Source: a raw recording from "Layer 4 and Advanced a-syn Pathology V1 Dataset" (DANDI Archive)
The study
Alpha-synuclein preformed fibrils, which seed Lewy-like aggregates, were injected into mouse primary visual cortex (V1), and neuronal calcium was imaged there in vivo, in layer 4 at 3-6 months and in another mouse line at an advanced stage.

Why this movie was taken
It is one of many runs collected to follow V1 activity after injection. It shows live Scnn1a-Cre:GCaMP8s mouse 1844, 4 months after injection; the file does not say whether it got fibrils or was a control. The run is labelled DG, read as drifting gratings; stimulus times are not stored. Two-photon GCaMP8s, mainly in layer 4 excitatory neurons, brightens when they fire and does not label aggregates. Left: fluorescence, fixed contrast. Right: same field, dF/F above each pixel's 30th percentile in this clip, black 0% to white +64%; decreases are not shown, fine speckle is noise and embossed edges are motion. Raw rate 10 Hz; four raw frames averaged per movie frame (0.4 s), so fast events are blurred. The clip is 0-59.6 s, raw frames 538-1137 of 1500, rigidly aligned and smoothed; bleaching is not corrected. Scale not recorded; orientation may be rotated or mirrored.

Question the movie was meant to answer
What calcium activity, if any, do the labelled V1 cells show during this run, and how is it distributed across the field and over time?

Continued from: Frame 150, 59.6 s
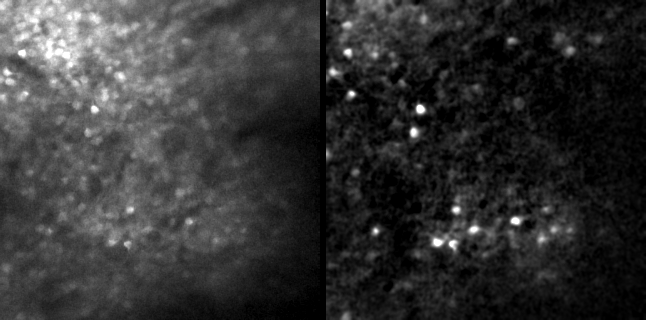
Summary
Layer 4 excitatory neurons combine thalamic visual input with local excitation under inhibitory control. Their spikes admit calcium, which GCaMP8s reports until the cells clear it. Throughout this minute, a few somata fired strongly in a crowd of quiet ones: typically about a dozen of the 146 soma-sized spots counted as active at some time were up together. Membership kept changing, but cells came back. The mid-field neuron that dominated 1.2-3.6 s fired again at 40.0-42.0 s, and another cell at 35.6-38.0 and 55.6-56.4 s. Close neighbours traded dominance at 29.6-30.8, 36.0-37.6 and 56.8-58.0 s.

Local groups appeared near 14.0, 29.6-31.2 and 59.6 s. Over them, a shared signal rose and fell by roughly 10-20% across the whole field, for example up at 14.0, 21.2, 31.6, 41.6 and 58.0 s and down at 16.0, 28.0, 44.4, 48.0 and 51.6 s. It grew with local brightness and did not follow tissue displacement, so neuropil calcium is its likeliest main source; movement mostly added embossed or smeared edges.

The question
The movie answers this partly. Labelled cells clearly show calcium activity: compact somata brighten in dF/F and, outside the densest region where the raw display is at its limit, in raw fluorescence (1.6, 40.0 and 59.6 s). Strong firing is sparse and scattered, including in dim tissue, with occasional local groups and no travelling wave. Over time it rotates among cells and continues to the end, on top of a broad fluctuation shared by the whole field.

The broad component (31.6, 58.0 s) probably reflects neuropil, since it appears even when the tissue is still, but a change in excitation light or axial movement cannot be fully excluded. In its troughs 93-98% of the field is below baseline and decreases are not displayed, so these frames look more silent than the cells may be. Saturation, 0.4 s averaging and the clip-based baseline hide spike timing, true amplitude and constantly active cells. Without stimulus times, visual responses cannot be separated from spontaneous firing, and nothing here identifies fibril treatment or aggregates.

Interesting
1. The shared signal tends to recur about every 4 s (for example rises at 10.0, 14.0, 17.2 and 21.2 s, and 31.6, 35.6 and 40.0 s; autocorrelation 0.31 at 4.0 s, above 99% of random traces of similar smoothness). The regularity fades beyond one cycle. Four other runs labelled as drifting gratings also show spacing near 4 or 8 s, and the one spontaneous run examined does not. A stimulus cycle driving neuropil would explain this; in mouse V1 layer 2/3, neuropil follows moving gratings more reliably than somata and fluctuates coherently over at least 200 µm (PMC5519560). I am moderately confident of the rhythm and less of its cause. Stimulus logs and more spontaneous runs would test it.

2. Close neighbours repeatedly hand over firing (29.6-30.8, 36.0-37.6, 56.8-58.0 s). They may have different tuning, as preferences in mouse V1 are intermingled with only weak clustering (PMC4974656), or may interact locally. I am fairly sure of the alternation and unsure of its cause. Motion-corrected, neuropil-subtracted traces aligned to grating direction would test tuning; perturbing single cells would test interaction.

3. Individual neurons switch state over tens of seconds: some return after long quiet, and one mid-field neuron active on and off until about 45 s then stays silent apart from a brief weak return at 52.4 s. In other work about 90% of layer 4 cells respond to gratings (PMC7092962), so sparseness here may reflect which stimuli were shown as well as arousal. My confidence is good for the changes and low for the reason. Repeated trials with pupil and running records would separate these.

